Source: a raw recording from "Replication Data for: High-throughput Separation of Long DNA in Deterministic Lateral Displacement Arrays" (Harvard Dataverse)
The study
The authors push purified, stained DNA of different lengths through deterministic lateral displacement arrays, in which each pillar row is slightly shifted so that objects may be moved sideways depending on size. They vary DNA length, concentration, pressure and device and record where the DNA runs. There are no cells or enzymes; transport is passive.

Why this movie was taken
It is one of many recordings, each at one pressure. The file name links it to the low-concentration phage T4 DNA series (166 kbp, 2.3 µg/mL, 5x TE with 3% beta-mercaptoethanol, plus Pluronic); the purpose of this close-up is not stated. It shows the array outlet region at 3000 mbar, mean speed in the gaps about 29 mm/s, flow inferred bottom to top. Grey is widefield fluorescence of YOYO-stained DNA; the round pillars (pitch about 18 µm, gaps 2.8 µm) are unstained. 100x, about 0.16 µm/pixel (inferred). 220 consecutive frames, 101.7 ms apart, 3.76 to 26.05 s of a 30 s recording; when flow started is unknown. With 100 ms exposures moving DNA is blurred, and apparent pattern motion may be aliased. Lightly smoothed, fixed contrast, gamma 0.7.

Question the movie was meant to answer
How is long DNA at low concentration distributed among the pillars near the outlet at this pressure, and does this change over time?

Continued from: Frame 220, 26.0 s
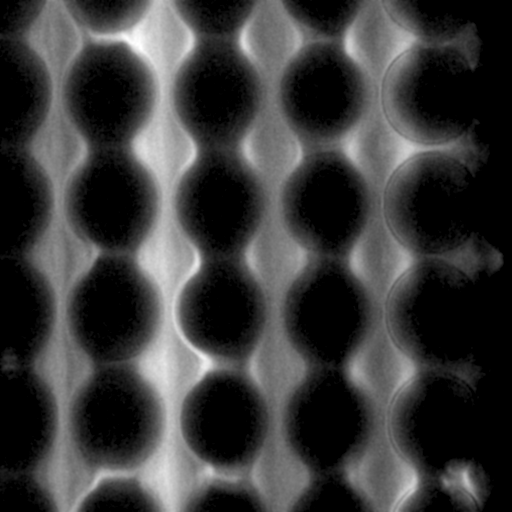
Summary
Pressure drives long, flexible T4 DNA through the array, while pillars catch some chains and drag pulls them free. At about 29 mm/s, free molecules cross many pillars per exposure, so the haze is a time-averaged DNA load. From 3.8 s, DNA fills the inner lanes and is sparse beyond the third complete column. At 4.8 s the next lane fills within one exposure and mostly stays filled; by about 7 s all inner lanes fall to roughly half their earlier signal, then hold level. The margin beyond the fourth column fills and empties every few tenths of a second until 26.0 s. The lane between the first two complete columns is densest in more than nine frames out of ten and does not follow the margin, probably because supply fluctuates upstream.

Chains hook on upstream pillar faces, sometimes building saturated tangles (6.7, 9.2, 13.0, 13.7, 15.7, 19.8, 21.0, 25.2 s) that usually vanish within a frame or two. A bright sheath downstream of one tangle disappears with it at 21.1 s, suggesting stripped DNA. DNA rings a whole pillar for one frame at 9.3 s; another ring holds from 23.4 to 24.1 s and is gone by 24.4 s. The column beyond the fourth almost touches it, leaving sheltered pockets that repeatedly load and empty. Focus changes after about 18 s, so later sharper lanes and darker pillars do not by themselves show new behaviour.

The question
The movie answers the question partly. DNA is unevenly distributed: it occupies the inner lanes, thins around the fourth column, and reaches the outer pockets intermittently, with local deposits on pillars and in pockets. Two changes last: the outer lane rises from about half the inner-lane signal before 4.7 s to nearly the same after it, and the overall signal halves between about 4 and 7 s. From 7 s to the focus change, the distribution fluctuates within fractions of a second without a trend. The margin is dark at 3.8, 14.8 and 26.0 s and filled at 5.1 and 20.7 s.

Whether bumping causes the pattern remains unclear: the sample enters beside DNA-free buffer, and neither the inlet distribution nor single trajectories are visible. Whether the halving is supply or lamp is also unknown. Margin swings last about 0.1–0.2 s, but inner-lane swings are faster than the frames, so true rates cannot be measured, and one pressure cannot show pressure dependence.

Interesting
First, pillar-bound tangles may act as short-lived reservoirs that collect chains and release them into particular streamlines. Confidence is moderate for 21.0–21.1 s, but low as a general source of streams, because many already exist at the upstream edge. Millisecond strobed imaging that includes the upstream array, with sparse DNA in a second dye, could test this.

Second, margin pockets may pass clumps downstream through a nearly closed gap, as suggested at 11.2–11.3, 17.2–17.4 and 20.8–21.0 s. Retention is well supported and fits pockets that open mainly toward the stream, but no DNA is seen inside the gap and clump identity is uncertain. Faster imaging of sparsely two-colour DNA would separate transfer from new arrivals; flow-tracer beads would reveal slow or recirculating fluid.

Third, lane loads fluctuate partly independently, perhaps through upstream clogging and release or an elastic flow instability. That the fluctuations occur is fairly certain; their cause is speculative. Related pillar arrays show DNA waves at high flow speed in λ DNA at about four times the overlap concentration [PMC10893274]; this sample is far more dilute, which makes such waves less expected. Comparing pressures, dilutions and shorter DNA, with simultaneous upstream imaging and tracer beads, could distinguish these. Measuring DNA length before and after passage would also show whether tangles break chains.

